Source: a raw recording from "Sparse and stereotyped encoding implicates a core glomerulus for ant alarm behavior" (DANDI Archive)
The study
The authors image odour-evoked calcium in the antennal lobe, the brain's first smell centre, of living clonal raider ants (Ooceraea biroi). They ask how alarm pheromones are represented across glomeruli and how alike this is between individuals.

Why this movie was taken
It is one of many recordings, each with one odour (alarm pheromone, general odorant or paraffin oil control), and belongs to the general odorant set. A 55-day-old adult worker (ie1-DsRed, ObirOrco-QF2, 15xQUAS-GCaMP6s) expresses GCaMP6s in olfactory sensory neurons; a glomerulus brightens as calcium rises in their axons. The right antennal lobe is imaged by two-photon; up is lateral, right anterior, though the picture may be rotated or mirrored. 48% 3-hexanone is given from 2.3 to 7.3 s. 40 volumes, about 1.2 s apart, cover 0 to 47.18 s. Pixels are 0.385 µm (each panel about 148 µm wide). Left: fluorescence, dim planes brightened. Right: largest rise among planes over the first two volumes, black 0% or less, white +219%; falls are not shown. Both are maximum projections of 8 of 33 planes (35-140 µm deep), so depth is lost. Sideways shifts were corrected, but movement or depth drift can leave speckle, patches or bright edges. Bleaching was not corrected.

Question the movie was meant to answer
Does calcium fluorescence in the antennal lobe change around the 3-hexanone stimulus, and if so where, when and for how long?

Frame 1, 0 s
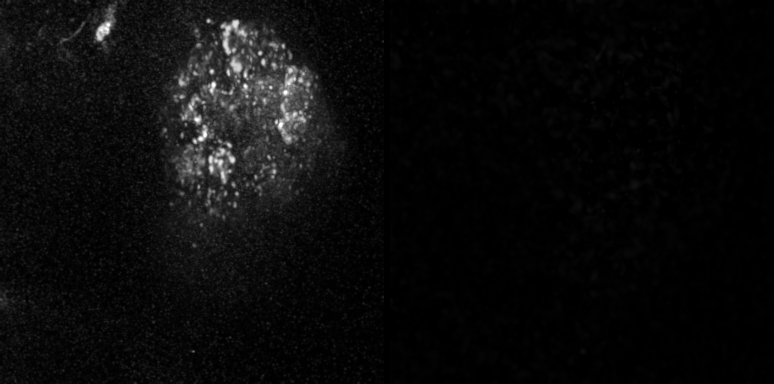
The olfactory sensory neurons are at rest, with the odour due in just over 2 s. Their cell bodies lie in the antenna, where odorant receptors pair with Orco to form odour-gated cation channels. In insects generally, neurons carrying the same receptor send their axons to the same glomerulus, so an odour becomes a spatial pattern of active glomeruli; clonal raider ants have about 500 of them. When an odour opens the channels, spikes travel to the axon terminals and calcium enters, driving transmitter release onto projection and local neurons. GCaMP6s reports only this sensory input, and its slow decay will outlast the calcium itself.

The labelled axons fill a compact, oval antennal lobe, and their resting fluorescence is uneven, with dense puncta grouped in clusters. These puncta are probably terminals or varicosities rich in indicator, or indicator aggregates, so their brightness does not by itself mean activity. Individual glomeruli are hard to separate because depths overlap. The change map is almost black, as expected, since this volume helps define the baseline; its faint mottling is within noise.

The 3-hexanone, a volatile ketone, will test which glomeruli receive input, whether few or many, and how long calcium stays raised.

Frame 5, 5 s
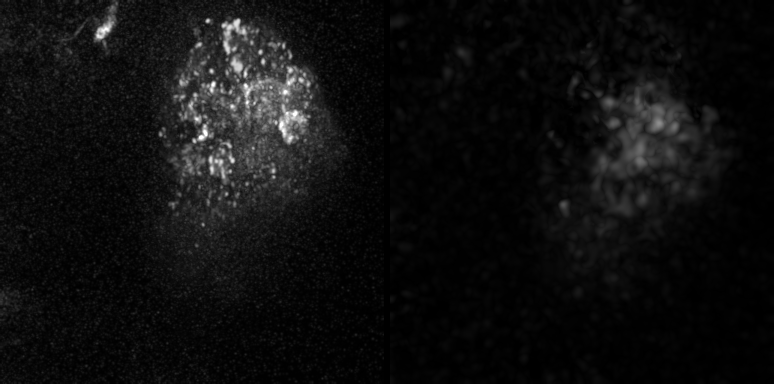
Sensory axons across a large part of the antennal lobe have now raised their calcium, most likely because 3-hexanone has reached the antenna and opened Orco channels in neurons of several receptor types. GCaMP6s shows no broad rise in the 2.4 and 3.6 s volumes, then a clear one by 4.8 s, about 1.3-2.5 s after nominal odour onset. Odour travel to the antenna probably accounts for much of that lag, with indicator rise and the 1.2 s sampling adding to it.

The rise fills the lobe's central and nominally anterior parts and largely spares the opposite side. Rounded peaks within it could be single glomeruli, but overlapping depths prevent counting them. The diffuse neuropil between puncta brightens too, supporting real calcium entry. Some puncta clusters also change shape, so tissue movement probably adds isolated spots and edges. A small focal rise near odour onset, faintly present beforehand, is probably movement as well.

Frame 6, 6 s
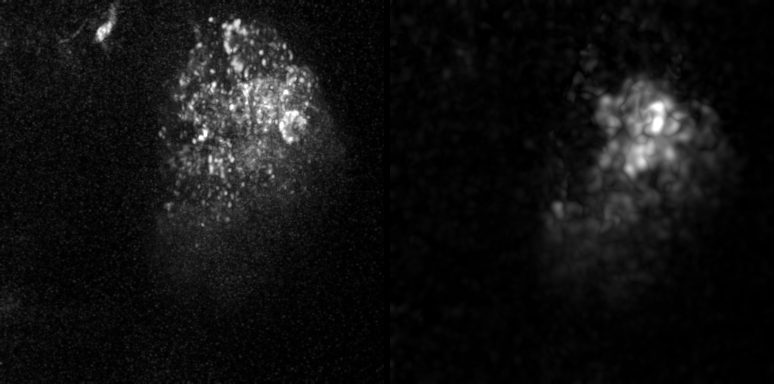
Calcium in the sensory axons is still climbing steeply while 3-hexanone is on, and the input is becoming strongly uneven across the antennal lobe. In one volume the rise of 4.8 s has roughly doubled across the core, from about +45% to +90%, and the strongest spot, in the central, nominally anterior neuropil, now reaches the top of the scale, about +219%. Continued spiking probably keeps calcium entering the terminals, while slow GCaMP6s adds to the build-up.

The core resolves into a bright paired peak and a second group on its nominally medial side, with peaks roughly 6-15 µm across, plausibly single glomeruli or small groups of them. Neurons with more sensitive receptors would drive these hardest, though low resting fluorescence can also inflate a percentage rise. A weaker rise along the medial border, already begun at 4.8 s, doubles in step with the core, so those axons are recruited at the same time but more weakly.

The puncta cluster at the anterior edge now looks like a ring and has itself risen by about 70%, so calcium entry probably lights it, whatever movement adds. Puncta in the medial cluster fade and change pattern, so some shift in depth is also likely. The neuropil around the core brightens diffusely, so movement alone is unlikely to explain its response.

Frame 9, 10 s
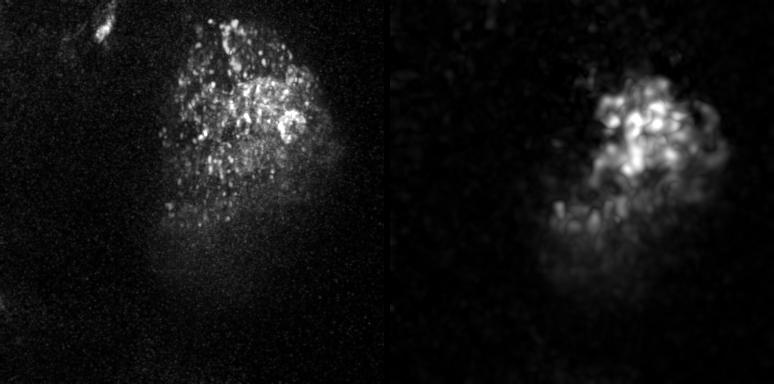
The sensory input has passed from a steep climb to an uneven plateau, with different groups of axons reaching it at different times. The paired peak that led the response is already near its plateau by 6-7 s and stays at or close to the top of the scale, where small changes cannot be read. The group beside it, nominally posterior and medial, was at only about 70% of its 10 s level at 6 s; it keeps rising to near the top of the scale by 8-10 s, and more rounded peaks brighten around them. Receptor types probably differ in sensitivity, adaptation and firing duration; inhibition of the terminals by local neurons, known in *Drosophila* (PMC4994068), could also shape the plateau, though depth drift might shift relative brightness.

At the medial border, the weak diffuse rise has become a row of small distinct spots, plausibly glomeruli. The anterior arc beside the bright puncta cluster could be a glomerular rim or a movement edge.

Calcium remains high over 2 s after nominal offset, but given the onset lag, lingering odour and slow GCaMP6s decay could explain this without continued firing in clean air.

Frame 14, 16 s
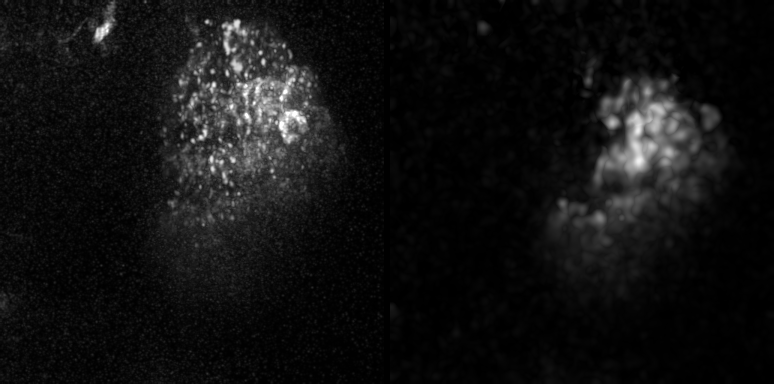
The sensory axons have begun a slow recovery, and calcium is still well raised over 8 s after nominal odour offset. The core holds its strongest peaks near the top of the scale until about 12 s, then dims from 13 s onward, ending about a fifth lower overall. Falling odour and adaptation probably reduce spiking, while pumps and exchangers clear calcium from the terminals. GCaMP6s decay, usually seconds or less, is unlikely to explain so long a tail alone. Lingering odour, prolonged firing or slow calcium clearance probably contributes.

The groups recover at different rates without the response moving to a new region. The paired peak, first to rise, loses about 30%, while the posterior-medial column loses only 10-20% and becomes the strongest part. The weak medial row persists, and one of its spots keeps climbing until about 13 s, after the core has begun to fade, so its axons are probably among the slowest driven.

The anterior arc has become a compact rounded patch that lasts while the core fades. A glomerulus with prolonged input now seems likelier than a passing movement edge, but depth drift could still reshape it.

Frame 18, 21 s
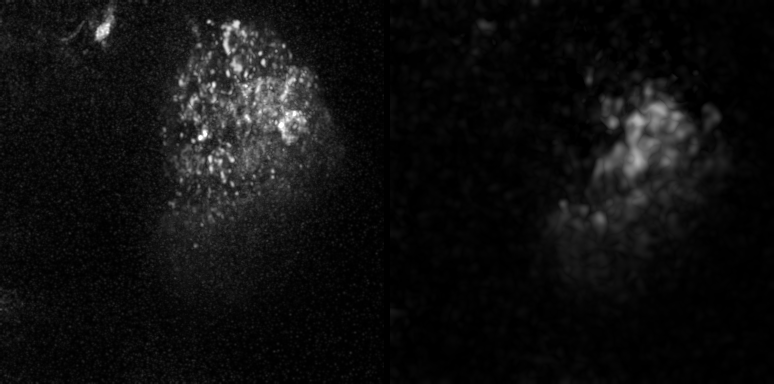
The sensory axons hold their calcium to about 18 s and then lose ground together: over the next 2.5 s the rise falls by roughly 30%, yet about 13 s after nominal odour offset the core is still clearly raised. The posterior-medial column, the groups on its anterior side and the medial row all drop by about a quarter to a third in this step, so the response dims in place rather than shrinking to the axons that were driven hardest. A shared fall in odour or in residual firing would do this, with clearance of calcium now outpacing its entry. A small tissue shift could add to so synchronous a step; bleaching probably adds little, because labelled terminals outside the response barely dim over the same volumes. Weaker responses in the medial band remain above the noise.

The anterior patch dims with the rest and thins to an arc, and the neighbouring puncta ring loses brightness and shape as well. That shared time course fits odour-driven input, although depth drift could be reshaping both.

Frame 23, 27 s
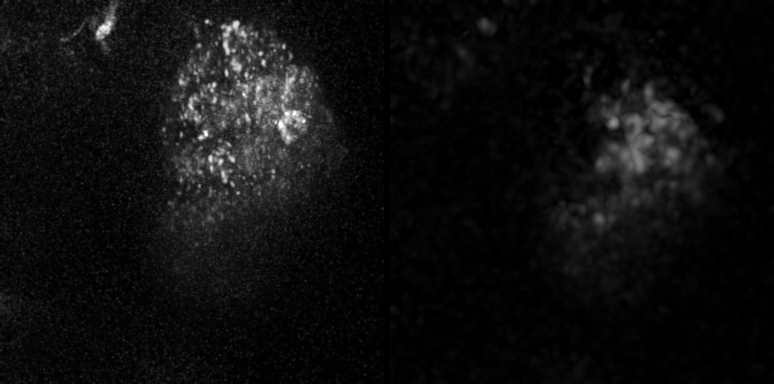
The sensory axons are still clearing calcium, and the slow tail is flattening into a more even pattern, with the core still raised about 19 s after nominal odour offset. The posterior-medial column stays the strongest part through 22-23 s, then loses perhaps a quarter of its level by 27 s, while the weaker peaks on its anterior side fall less. Proportional decay alone would narrow such differences. The persistence fits residual odour, low-rate firing or slow calcium extrusion, which this recording cannot separate.

A small peak at the core's posterior-lateral edge barely declines and now ranks among the brightest, so its axons may recover more slowly, though a fixed movement offset could mimic this. One spot in the medial row also remains distinct, at about half its maximum, so the response still reaches beyond the core.

The column blurs at 24 s and sharpens again at 25 s, and the anterior arc keeps changing form. These brief reversals probably reflect depth jitter rather than renewed input.

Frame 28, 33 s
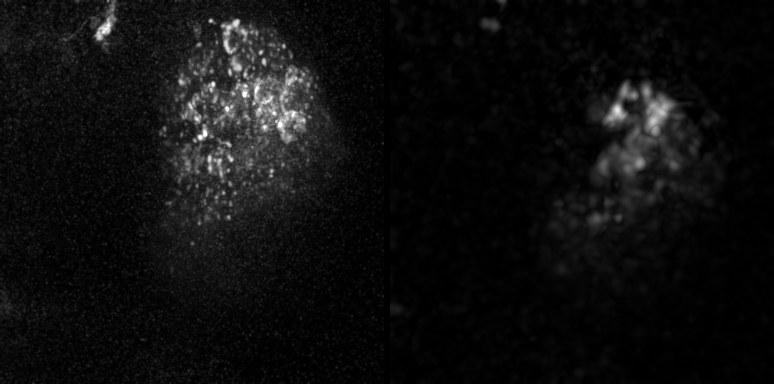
The odour-driven input to the central core is still fading about 25 s after nominal odour offset, but the lateral part of the response now breaks the smooth recovery. The posterior-medial column holds to about 31 s, then drops by about a quarter in the single volume at 33 s, a step abrupt enough that movement probably adds to continued calcium clearance. Meanwhile a posterior-lateral spot grows from 28-29 s and an anterior-lateral patch from 30 s; by 33 s they are the strongest parts of the response. The anterior-lateral patch is not new territory: it largely overlies the paired peak that led the response.

Late firing of these axons is therefore possible, but no new odour pulse is scheduled, and depth drift is the likelier cause. Puncta across the lobe stretch into short arcs and rings, the thin fibre outside the lobe dims or slips aside at 30-31 s, and a false-looking rise strengthens beside the bright structure there. The new patches also have sharp edges, as expected if labelled terminals shift between planes. The slow-recovering posterior-lateral peak I noted at 27 s loses its separate identity in this change, so movement now seems likelier there too.

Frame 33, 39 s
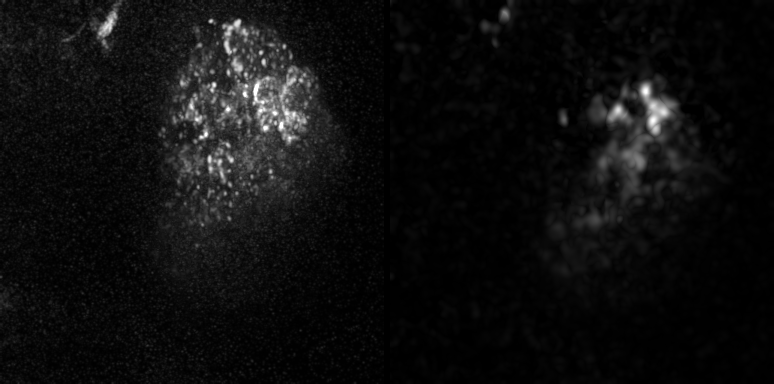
The core's sensory axons keep a weak residual rise about 31 s after nominal odour offset, with little further recovery over these 6 s. The posterior-medial column blurs into a diffuse band but stays near +60%, and the medial row is close to noise apart from one distinct spot. Remaining calcium entry may roughly balance extrusion, or a fixed depth offset may hold part of the signal up.

The anterior-lateral patch, over the former paired peak, instead strengthens and sharpens into two or three compact peaks by 36-38 s, then holds. The labelled puncta beneath it rearrange into a bright arc and adjoining rings, probably the rims of glomeruli entering the imaged planes. This match strengthens the movement explanation. In an ethanol trial in this ant, small isolated spots also rose by over 100% late on without a broad response, but they were smaller than this patch, so late firing here cannot be excluded.

A rounded posterior-lateral patch brightens at 35 s and then weakens, while an isolated spot emerges at the lobe's posterior edge and persists. Both are probably displaced terminals too. The thin outside fibre is clear, so tissue movement is probably uneven rather than one steady drift of the whole brain.

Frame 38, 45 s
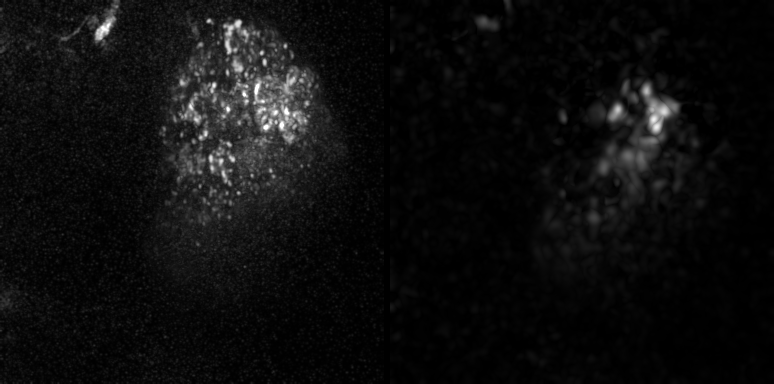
The core's sensory axons resume a slow decline over these 6 s, and the posterior-medial column remains a weak, diffuse band still above its surroundings about 38 s after nominal odour offset. It falls from about +60% to +50%, brightening slightly at 40 and 44 s and dimming between, no more than flicker. Calcium extrusion probably again exceeds what little still enters. Bleaching would lower the signal, so it cannot explain the residue. Slow calcium clearance, lingering odour or low-rate firing could, as could a fixed depth offset from the baseline. The medial row continues to sink toward noise.

The anterior-lateral patch persists, but its most lateral peak weakens by 45 s while those beside it hold. The rings of terminals beneath it blur into a filled cluster, so tissue is still shifting there. The posterior-edge spot also fades from 42-44 s. Neither behaves like a clear second odour response, so the timing of recovery is most safely judged from the core.

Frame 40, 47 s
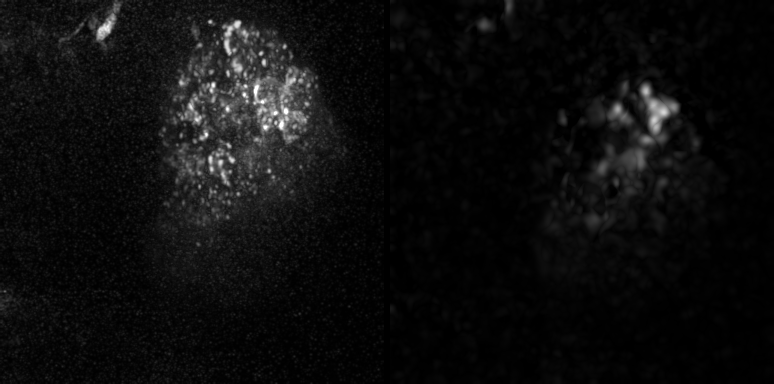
The core's sensory axons have not fully returned to their starting fluorescence when the recording ends, about 40 s after nominal odour offset. The posterior-medial column has shrunk to a small diffuse band, but it still stands near +45%, about a quarter of its peak, while the weaker medial row is close to noise. Slow calcium clearance, lingering odour or low-rate firing could hold it up, or a depth offset could mimic it.

The anterior-lateral patch stays strongest but dims slightly, while terminals beneath it re-form arcs and rings and thin edges appear across the lobe. Tissue is still shifting, so this patch remains weak evidence for late input.

Overall, calcium rose by 4.8 s in the central and nominally anterior lobe, plateaued unevenly at about 7-12 s and then declined over tens of seconds. This rise was broad and timed to the odour, so it probably reflects sensory input. A single trial cannot prove that 3-hexanone itself caused it, but an ethanol trial in the same ant lacked any comparable rise (about +20% at most in the core, against nearly +120% here), which argues against the air pulse alone.

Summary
Odorant receptors paired with Orco turn odour binding into spikes in the antenna, and calcium entering the axon terminals then drives transmitter release in antennal lobe glomeruli. GCaMP6s here reports that sensory input, not the output of projection neurons. At 0 s the axons are at rest, and no broad rise appears through 3.6 s. By 4.8 s calcium has risen across the central and nominally anterior lobe, and by 6 s it has about doubled in the core. A paired peak nears its plateau at 6-7 s, while the posterior-medial group climbs to the top of the scale by 8-12 s, with a weaker row along the medial border. From 13 s the core declines over tens of seconds, with a drop of about 30% at 18-21 s that all groups share, probably as odour or spiking dwindles and calcium is cleared. A band about a quarter of its peak remains at 47 s. From about 28 s, lateral patches brighten as labelled terminals rearrange into arcs and rings; one overlies the early paired peak. Those patches are more likely depth drift than renewed input.

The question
Yes: fluorescence rises in the central and nominally anterior lobe, with a weaker medial band, while the posterior and most lateral parts are largely spared. The rise begins between 3.6 and 4.8 s, plateaus at about 7-12 s, is still clear in the core at 21-27 s and is weak but measurable at 39-47 s. The movie answers where and when clearly at regional scale, from the 0, 4.8, 6 and 10 s frames. It answers duration only partly, because drift distorts the late frames (33-47 s). It cannot count glomeruli or show decreases, and one trial cannot prove that 3-hexanone was the cause. Other recordings help: ethanol in the same ant raised the core by about 20% at most, against nearly 120% here, and paraffin oil in another ant gave only scattered spots. Broad responses to 48% 3-hexanone are known in young workers but not in 60-day-old ones (PMC11265976), so this breadth at 55 days is notable.

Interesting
1. Neighbouring axon groups reach their plateaus at different times (6-7 s against 8-12 s, and about 13 s for one medial spot). Receptor types may differ in sensitivity or adaptation, or local neurons may inhibit terminals. Moderate confidence, since drift could contribute and the fastest peak saturates the scale. Test: repeated trials at several concentrations with faster, plane-by-plane imaging, then block GABA receptors.

2. The core stays raised tens of seconds after odour offset. Lingering odour, prolonged firing (seen after intense odour in *Drosophila*, PMC4994068) or slow calcium clearance could sustain it. Confidence is high to about 27 s and moderate for the final residue, because another 3-hexanone trial in this ant, with a rise over three times larger, also kept over a quarter of its core peak at 47 s. Test: measure odour with a photoionisation detector, record from antennal sensilla and correct for drift using the DsRed signal if it is visible in the lobe.

3. The medial puncta cluster changes pattern from about 6 s and has largely returned to its resting form by 21 s, suggesting that the brain shifted during the odour response. The ant may move when it smells 3-hexanone. Low confidence, because the cluster changes again near 31 s without odour, and the thin outside fibre dims only for one volume near 10 s. Test: film the antennae and muscles during odour and oil trials.

